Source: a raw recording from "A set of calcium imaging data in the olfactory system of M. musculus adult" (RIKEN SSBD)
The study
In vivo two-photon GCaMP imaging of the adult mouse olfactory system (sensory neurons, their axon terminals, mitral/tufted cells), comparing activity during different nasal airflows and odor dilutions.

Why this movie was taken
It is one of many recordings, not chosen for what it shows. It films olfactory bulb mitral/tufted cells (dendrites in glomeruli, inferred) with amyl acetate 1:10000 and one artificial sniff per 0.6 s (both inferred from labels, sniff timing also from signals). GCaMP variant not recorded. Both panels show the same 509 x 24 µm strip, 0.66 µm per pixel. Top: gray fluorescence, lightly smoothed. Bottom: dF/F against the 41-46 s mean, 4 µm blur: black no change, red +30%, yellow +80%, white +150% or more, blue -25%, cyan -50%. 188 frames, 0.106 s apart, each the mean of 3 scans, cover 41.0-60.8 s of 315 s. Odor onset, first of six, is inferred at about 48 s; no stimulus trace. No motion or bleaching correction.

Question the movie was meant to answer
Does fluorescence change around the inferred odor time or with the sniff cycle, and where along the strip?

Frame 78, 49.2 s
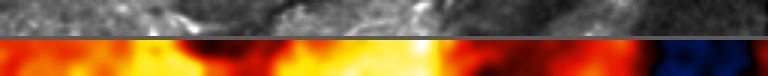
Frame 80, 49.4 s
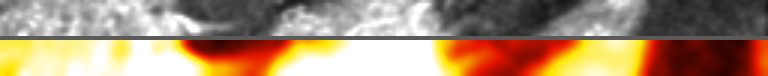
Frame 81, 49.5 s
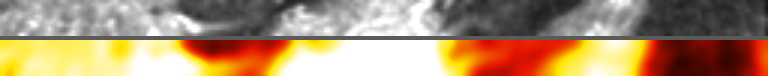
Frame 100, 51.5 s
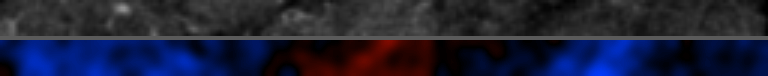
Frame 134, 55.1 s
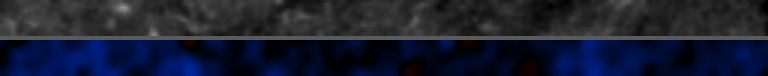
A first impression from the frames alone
Post-odor undershoot is glomerulus-specific and does not scale with excitation. Seen: within about two sniffs of its peak the farther stretch falls 10-20% below its pre-odor mean, to about 25% at its core. It keeps the slanted outline of its odor response and stays low for seconds in the kymograph. The middle responded most (beyond the display limit) yet stays at or slightly above its mean until about 51.5 s. The near end is intermediate. Established: mitral/tufted suppression can follow inhibition, after-hyperpolarization or reduced sensory release. Inference: a cell-intrinsic consequence of calcium load would predict the deepest dip in the middle, so a glomerulus-specific mechanism is more likely, such as presynaptic depression, unequal lateral inhibition, or receptor neurons that fall silent after odor. My notes say the continuous-airflow recording lacks this early dip, so it may depend on pulsed flow.

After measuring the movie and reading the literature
After odor, sniff-driven pulsing fades and baseline dips
In one recording from one mouse, two of three odor-driven spots in the brain's smell center pulsed clearly with odor-free sniffs, and after one odor both lost part of that pulsing and dimmed for seconds, while the third, which answered the odor at least as strongly but barely pulsed, did not dim.

The tests that would settle this could not be run: the other five presentations, odor-free trials, and imaging of receptor axons. What follows is one presentation in one mouse.

Seen: three stretches of mitral/tufted dendrites respond strongly to amyl acetate. Afterwards two of the three fall below their pre-odor mean, far by 13% (core 19-28%) and near by 7%; the middle, which responded most, stays at +2%. Far's dip exceeds every pre-odor window of similar length, although slow decline before the odor could account for up to half of it. The first reader's observation is therefore correct.

The reader also concluded that the dip is glomerulus-specific and does not scale with excitation. Between stretches that holds. What it does follow is how strongly a stretch brightened with odor-free sniffs before the odor: far most, near next, middle least, in 3 of 3 odor-driven stretches. That order alone has a 1 in 6 chance. After the odor this sniff-locked signal fell to about half in far and two thirds in near, then partly recovered with the mean. Across 37 odor-responsive columns the rank correlation is -0.96, and it survives independent pre-odor halves, uncapped columns and brightness control. Two stretches with sniff modulation but weak odor responses, the second gap and the end, did not dip.

Several measurements go against a simple law. Within far, the dip follows odor peak as well as sniff amplitude. Within the middle the relation changes sign with the method. Troughs fell as well as peaks, and near dips less per unit of sniff signal than far.

Processing could inflate the column correlations: the 4 µm blur and glomerular edges make neighbours alike. Averaging three scans (0.106 s) cannot create a 0.6 s rhythm or a seconds-long dip. Using 41-46 s as reference makes any fading signal look like a dip, and the excerpt hides whether this repeats. Detector offset affects percentages, but absolute gray gives the same ranking. Axial drift cannot be excluded as a contributor.

Under continuous airflow none of the three stretches shows an early dip, consistent with a need for pulsed air, in one movie.

My reading, at 0.6, is that the undershoot is mostly missing sniff-evoked excitation. The site is untested: receptor adaptation, presynaptic inhibition and lateral inhibition remain open. The nearest opened paper, PMC8059884, links M/T suppression to reduced glutamate drive. What may be new is the dependence on prior odor-free sniff response. The probable source, Iwata et al. 2017, could not be read.

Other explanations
1. Lateral or local inhibition after the odor, including inhibition scaling with ongoing activity. For: troughs fall as well as peaks; end not dimmed, so it would be selective. Against: far does not dip with continuous flow at a similar odor peak (1.09), though the middle response was smaller there (0.90 vs capped 1.47). Not excluded: 0.25.
2. Presynaptic depression or GABA-B block of sensory terminals. It gives the same loss of sniff drive; M/T imaging cannot separate it from receptor adaptation. Counted within the best explanation, about 0.3.
3. Cell-intrinsic after-effect scaling with calcium load. For: within far, the dip follows odor peak (7 columns, -0.93). Against: the middle, with the largest response, has no dip; far with similar load under continuous flow has none. Lingering calcium could hide a small dip. 0.07.
4. Axial drift, bleaching or hemodynamics. For: far declined 0.008/s before odor and was still low at 61 s. Against: abrupt onset, glomerular outline, partial recovery above the linear trend, no lateral shift, gap2 stable, end rising. Axial drift has no direct test here. Sole cause 0.08; contribution likely.
5. Display or processing artefact: see full report; 0.02.

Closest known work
Nearest: PMC8059884 (opened passages). Suppressed M/T calcium is nearly always accompanied by reduced glutamate drive, with OSN adaptation named as a possible cause. Same: suppression from lost input. Left as new: a post-odor dip ordered by the prior odor-free sniff response rather than by the odor response.
PMC13116878 (opened passages): uneven, partly airflow-driven glomerular baseline; cites Iwata for airflow responses in about 50% of glomeruli in OSN axons. Differs: no post-odor loss in passages read.
PMC7198493 (opened passages): mechanical responses of receptor neurons depend on cAMP, as odor responses do; OMP-knockout neurons stay suppressed about 4.7 s after one puff, heterozygotes return quickly. Differs: receptor neurons; in animals with OMP the silencing was not seen, which weakens it as support for receptor adaptation here.
PMC6597857 (opened passages): clean-air responses in 9.5% of superficial tufted cells; detecting suppression depends on baseline activity. No post-odor test in passages read.
PMC7378796 (opened passages): baseline sniff-locking in OSNs, MCs and TCs.
PMC5719977, PMC7335155, PMC4672005, PMC3610170, PMC6397952 (opened passages): adaptation, antagonism, sniff-predicted signals, concentration change; none showed this in the passages read.

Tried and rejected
Lateral motion: median shift at most 0.03 px. General failure of sniff delivery: gap2 modulation kept, end increased. Pure tonic shift with sniff modulation intact in far: fits worse than gain plus offset (mse 0.00196 vs 0.00053, one extra parameter). Regression from a shared pre-odor estimate: amplitude from 41-44.6 s against dip from 44.6-48.4 s still -0.95 in 37 columns. Ceiling effect: 25 uncapped columns still -0.95. Far's pre-odor fading of sniff amplitude (-0.0022/s) predicts 0.087 after odor, observed 0.049.
Not kept: 'almost perfect' scaling as a law, because it comes from three stretches and fails within the middle; gap2 subtraction (far 0.060 to 0.007), because gap2 as pure background is an assumption; any claim that sniff-independent activity is spared, because far fluctuations also shrank in continuous flow (sd 0.047 to 0.033). In continuous flow, dip vs odor peak gave rho +0.70, i.e. lingering signal in stronger responders.

